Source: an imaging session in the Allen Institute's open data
# When the gratings stop, a fifth of the neurons start

A mouse watches the same drifting stripes flash on and off more than two thousand times. Now and then the screen stays grey for a second. In this animal's visual cortex, that empty second brought one neuron in five to an average level of activity that it did not reach in the ordinary cycle of stripes and gaps. While the mouse was resting, the population as a whole was busier at the end of the pause than during the stripes.

This looks like surprise, but much of it has a plainer explanation. Large, moving patterns seem to hold many cells down, and these recover as soon as the pattern leaves. In primary visual cortex, stripes that stood still raised activity more than stripes that moved. Running then changed the balance there, in opposite directions near the surface and deeper down.

## The circuit and the experiment

Primary visual cortex (V1) receives signals from the eye through the thalamus. Its neighbour, the lateromedial area (LM), receives much of its input from V1 and projects back to it. In both, excitatory neurons share the tissue with a minority of inhibitory neurons, and a visual stimulus recruits both. Whether a given cell speeds up or slows down depends on which side wins.

The mouse was a female of four and a half months whose neurons, excitatory and inhibitory alike, could make a fast calcium indicator confined largely to the cell body. This design reduces stray light from the surrounding mesh of axons and dendrites. A two-photon microscope followed 1,128 neurons in V1 and 854 in LM for 73 minutes, about 11 times a second, at four depths per area between 64 and 405 µm. Most were presumably excitatory. The mouse had no task. It stood head-fixed on a disc and ran for 57% of the session.

For 27 minutes, one full-screen grating drifting at two cycles per second appeared for 367 ms at a time, separated by 334 ms of grey. Occasionally it came 200 ms early, came 150 ms late, or was held back for a whole cycle. The last case produced 68 pauses of a second or, once, longer. Just before and after this, mixed blocks showed 14 drift directions, stationary gratings and blanks to the same beat. Later blocks included the usual grating at irregular intervals, a grating of varying speed, a movie of shifting stripe-like noise, and small patches.

Activity is given as a percentage change in fluorescence, or in units of each cell's own standard deviation over the session (SD). All measurements come from this one session. Other people's results are attributed, and the mechanisms are proposals.

## One neuron in five climbs through the pause

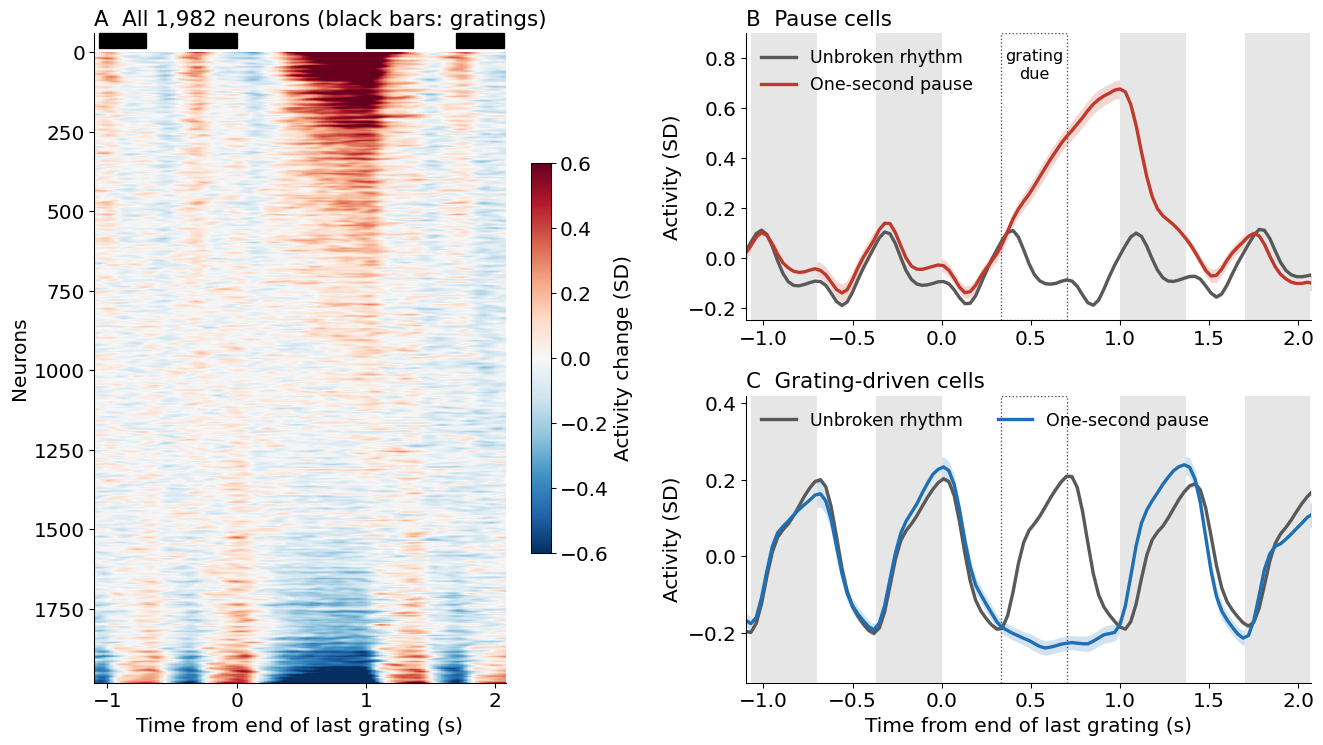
The usual grating pushed the population in both directions. During the rhythm it raised the signal clearly in 23% of neurons and lowered it in 20%, and the two effects nearly cancelled. In the mixed blocks, V1's mean change for gratings of all directions was 0.42%, no more than the 0.45% for a grey screen left on in their place. That tie hides two states. Gratings won during running, by 0.7% to 0.3%, and grey won at rest, by 0.8% to 0.2%.

Late in a pause, 407 neurons (21%) were significantly more active than during either the preceding gratings or the ordinary short gaps. I will call them pause cells. At ordinary moments in the rhythm, at most one cell met the same standard. Pause cells occurred at every depth in both areas. They made up 35% of V1 neurons at 332 µm, and 14 to 22% everywhere else. Only about a third were among the cells that the grating clearly lowered, perhaps because a short gap gives the rest little activity to lose.

The figure shows cells ordered and chosen on half of the pauses and displayed on the other half, with shading for the gratings on pause trials. Pause cells climbed steadily until the next grating arrived, then fell within about 200 ms. As a group they rose on all 68 occasions, but single cells were much less dependable. A typical member rose in seven pauses out of ten, where chance gives about five, and stood clear of its ordinary fluctuations in only one out of four. The grating-driven cells stayed quiet. On average they produced no echo of the missing stimulus.

The climb belongs to the cell bodies. The surrounding tissue brightened by only about an eighth as much, and 311 of the 407 cells still qualified with that background removed in full. Nor did it come from a startled stride: the mouse did not consistently change speed in pauses, and the climb was intact when the disc was motionless.

## The climb begins before anything is missing

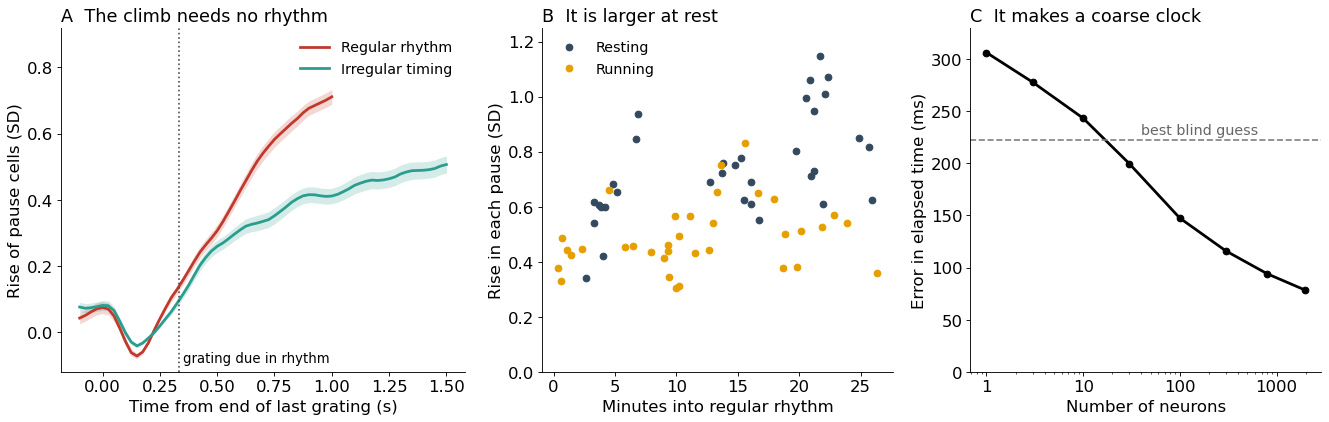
A cell that reports a missing stimulus has to wait until the stimulus is due. Pause cells did not wait. On average they turned upward about 140 ms after a grating ended, roughly 200 ms before the next was due. In a normal cycle the next grating cut the climb short. In a pause, the same climb simply continued.

They also needed no rhythm. When gratings came at unpredictable intervals, 93% of pause cells still rose on average during long gaps, and 70% did so significantly. Across all neurons, the pattern of rises and falls was similar under regular and irregular timing (correlation 0.75).

The likeliest mechanism is release from suppression. Millman and colleagues (2020) found that high-contrast gratings strongly engage somatostatin inhibitory neurons in mouse V1. The same gratings suppress VIP neurons, which normally restrain the somatostatin cells, and leave upper-layer excitatory cells less active than faint gratings do. If such inhibition fades over several hundred milliseconds, its targets will ramp up whenever the screen goes grey. Cell types were not identified here, and a rebound inherited from the thalamus could look the same, so this remains an inference. It agrees with Huang and colleagues (2026), who found ramps between stimuli in visual and parietal cortex even in naive mice given random intervals.

One result resists this simple reading: the climb was larger in the regular rhythm (panel A). Pause cells identified in the mixed blocks rose by 0.61 SD in the rhythm and by 0.38 SD under irregular timing. Most of the difference developed after the grating was due, and it persisted when running and resting were compared separately. Its size depends on which cells are counted, since the mixed blocks also kept a regular beat. Cells picked for their behaviour under irregular timing kept 85% of their rhythmic response.

The excess could be a real expectation signal. Knudstrup and colleagues (2024, preprint) reported extra V1 activity at omitted stimuli after days of sequence training. But gratings filled half of the time in the regular block and under a third in the irregular one, which also came later. Heavier stimulation followed by a stronger rebound would give the same result, and this session cannot separate the two.

## The population keeps coarse time, with or without a rhythm

Because cells rise and fall at different rates, their joint activity says how long the screen has been grey (panel C above). A handful of neurons was of little use. But between 0.2 and 1 s into a pause, 100 randomly chosen neurons gave the elapsed time with an average error of 147 ms on held-out pauses. Three hundred gave 116 ms and the whole population 78 ms. Always guessing the midpoint would give 222 ms. Pause cells alone gave 103 ms, so the information is not just the fading glow of cells that answered the last grating.

Much the same clock ran under irregular timing. Once each cell's starting level in the two blocks was allowed for, the rules that held in irregular gaps gave the time in rhythmic pauses to about 90 ms. The reverse worked for the first half second and then fell behind, reading a full second as 0.65 s, as the weaker late climb would predict. This is how a recovery process started by the end of each grating should behave.

Small errors of timing changed few cells much. A grating that came 150 ms late significantly changed the response of one neuron out of 1,982. One that came 200 ms early raised 10 and lowered 12, and grating-driven cells reached a slightly higher level, by about 0.07 SD. Small shifts added up, however. The whole population picked out 97% of early gratings and 31% of late ones, while mistaking 5% of punctual ones. The same pattern marked short gaps just as well under irregular timing, where there was no beat to violate, so it is probably a remnant of the previous grating and not a signal of surprise.

After a full pause, 252 cells were more active than usual during the returning grating. Two thirds of these were pause cells, probably still on their way down.

## V1 responds more to stripes that stand still

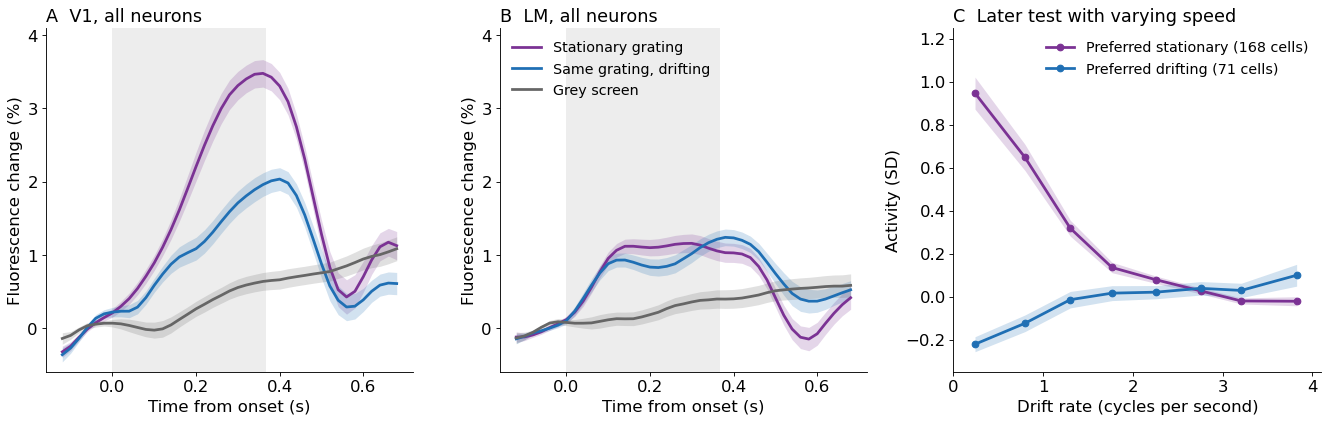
The strongest grating for V1 was the one that did not move. A stationary grating raised mean V1 fluorescence by 2.6%, against 1.5% for the same grating drifting, although the two were shown equally often in the mixed blocks. It activated 25% of V1 neurons, whereas each drifting direction activated 6 to 16%. The advantage was large near the surface, 3.5% against 1.3% at 71 µm, and it held in both running and rest. LM as a whole had no such preference, giving 1.0% to each.

A stationary grating among moving ones might stand out as an oddity, or might happen to park a bar in a favourable place. A later block argues against both as the whole explanation. There a grating drifted continuously at a speed unrelated to the mouse's running. The 168 cells that had preferred the stationary grating became steadily more active as it slowed, and were near their average level by two to three cycles per second (panel C). Two thirds of them significantly favoured slow motion. In V1 overall, 37% of neurons favoured slower drift and 17% faster. In LM the figures were 27% and 17%. Very slow drift was rare in that block too, so rarity may still contribute.

Pause cells leaned the same way: 47% favoured slow drift and only 9% fast, compared with 29% and 19% of other neurons. They were also thoroughly visual. Half responded to small patches at a particular place on the screen, and 88% repeated their pattern of activity across two showings of the movie. Many of the cells that seem to announce an absence are therefore ordinary visual neurons for which a large, brisk grating is the wrong stimulus.

Still stripes were more than a relief from motion, though. Cells that preferred them rose by about 0.75 SD for the stationary grating and by under 0.1 SD for a grey screen, and only about a third were pause cells. They needed the pattern to be there.

Muzzu and Saleem (2021) argued that V1 responses to a sudden halt in visual flow, often read as prediction errors, can be explained by a preference for slow motion. The present data fit that account. My guess is that V1 holds many cells tuned to slow patterns, and that fast full-screen motion also recruits inhibition, so that stillness drives one set of cells while grey frees a partly overlapping set. The V1 and LM fields viewed different parts of the screen, which could contribute to the difference between them.

## Repetition weakens the response early, and then it grows

Two thousand repeats did not steadily wear the response down. The loss came at the start. In the running mouse, grating-driven cells gave 0.39 SD to the usual grating when it was one of many directions, and 0.26 SD in the first minute of its unbroken repetition.

After that the response grew. From the first third of the rhythm to the last, it rose from 0.18 to 0.28 SD at rest and from 0.30 to 0.35 SD during running. When mixed directions returned, the resting response jumped to 0.49 SD. Adaptation to the repeated pattern had probably been present throughout, with a slower increase laid over it.

The pause response grew as well, from 0.54 to 0.72 SD, although the growth was clear only at rest (panel B of the second figure). It is tempting to call this the learning of a rhythm. However, responses in the mixed blocks were also larger after the rhythm than before it, so the increase was not specific to pauses or to repetition. A gradual change in arousal or excitability could explain it, as could the 5 to 11 µm by which the focus drifted during the session.

## Running quiets the surface of V1 and excites the depths

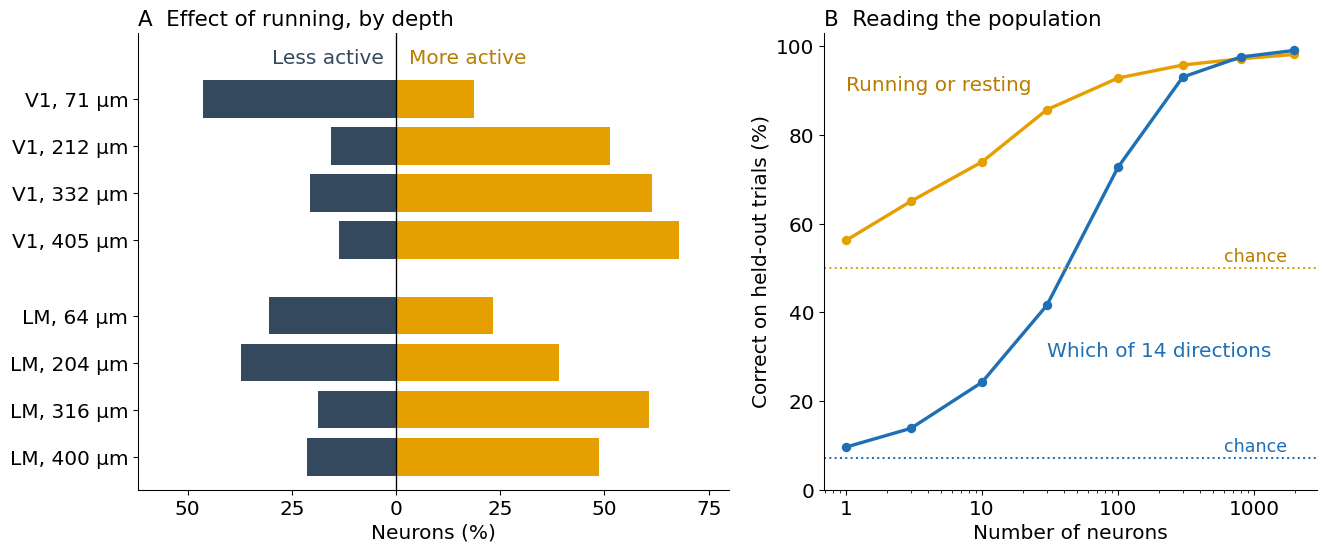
During the rhythm, 72% of neurons changed their activity when the mouse ran, and the sign depended on depth. At 71 µm in V1, 46% became less active and 19% more active. At 405 µm the balance was reversed, with 14% less active and 68% more. Part of that deep increase was shared with the surrounding tissue. With the background removed in full, the deep split narrowed to 31% down and 42% up, while the superficial one hardly changed. LM had a milder gradient and no net quieting at the surface: 30% down and 23% up at 64 µm, an even split at 204 µm, and 19% down against 61% up at 316 µm.

Movement of the brain can dim a cell by shifting it out of focus, but that is unlikely to be the explanation. The suppressed superficial V1 cells produced only a third as many sharp calcium transients during running, while their baseline barely moved. The effect also depended on what was on the screen. Superficial V1 was quieter during running with the usual grating, whether regular or irregular, but more active during running with the movie. A mechanical artefact should not reverse with the stimulus.

Running also changed who was heard. It doubled the response of V1's grating-driven cells to the repeated grating, even in the superficial plane where overall activity fell. Their counterparts in LM gained less than 10%. The contrast between areas was smaller in the mixed-direction blocks, with gains of 1.8-fold in V1 and 1.4-fold in LM. Meanwhile the pause response shrank, from 0.74 SD at rest to 0.49 SD during running. The whole population was more active late in the pause than during the gratings on 28 of 33 resting occasions, but on only 11 of 35 running ones.

Pakan and colleagues (2016) found that locomotion increases the activity of all three main classes of inhibitory neuron during visual stimulation, whereas somatostatin cells respond little to it in darkness. A plausible account of this mouse is that running strengthens both visual drive and the inhibition that the drive recruits. Well-matched cells gain, poorly matched superficial cells lose, and deep cells more often receive net excitation. No pupil or eye measurements were available, so these effects belong to running together with the arousal and eye movements that accompany it.

## Tens of cells report running, hundreds report direction

The animal's state was easy to read from almost anywhere (panel B above). Ten random neurons distinguished running from rest on 74% of held-out cycles, 30 neurons on 86%, and 100 on 93%. A hundred cells from any single depth in either area gave 89 to 94%.

Naming which of 14 directions had just appeared is a harder question, with a chance level of 7%. Thirty neurons were right on 42% of single presentations, 100 on 73%, 300 on 93%, and the whole population on 99%. Here depth mattered greatly. A hundred V1 cells at 212 µm scored 83%, but the same number at 71 µm scored about 44%. In LM the corresponding scores were 73% and 36%, and the deepest and dimmest LM plane also did poorly, at 48%.

The most superficial cells thus carried as much about running as the others and much less about these gratings than the cells just below them. That is what one would expect if state signals spread through all of these depths, while the topmost cells respond sparsely to large moving patterns. It also shows how little the average conveys. Averaged over directions and over running and rest, the gratings left V1's mean activity where a grey screen would have left it, yet the pattern of excited and suppressed cells identified them almost perfectly.

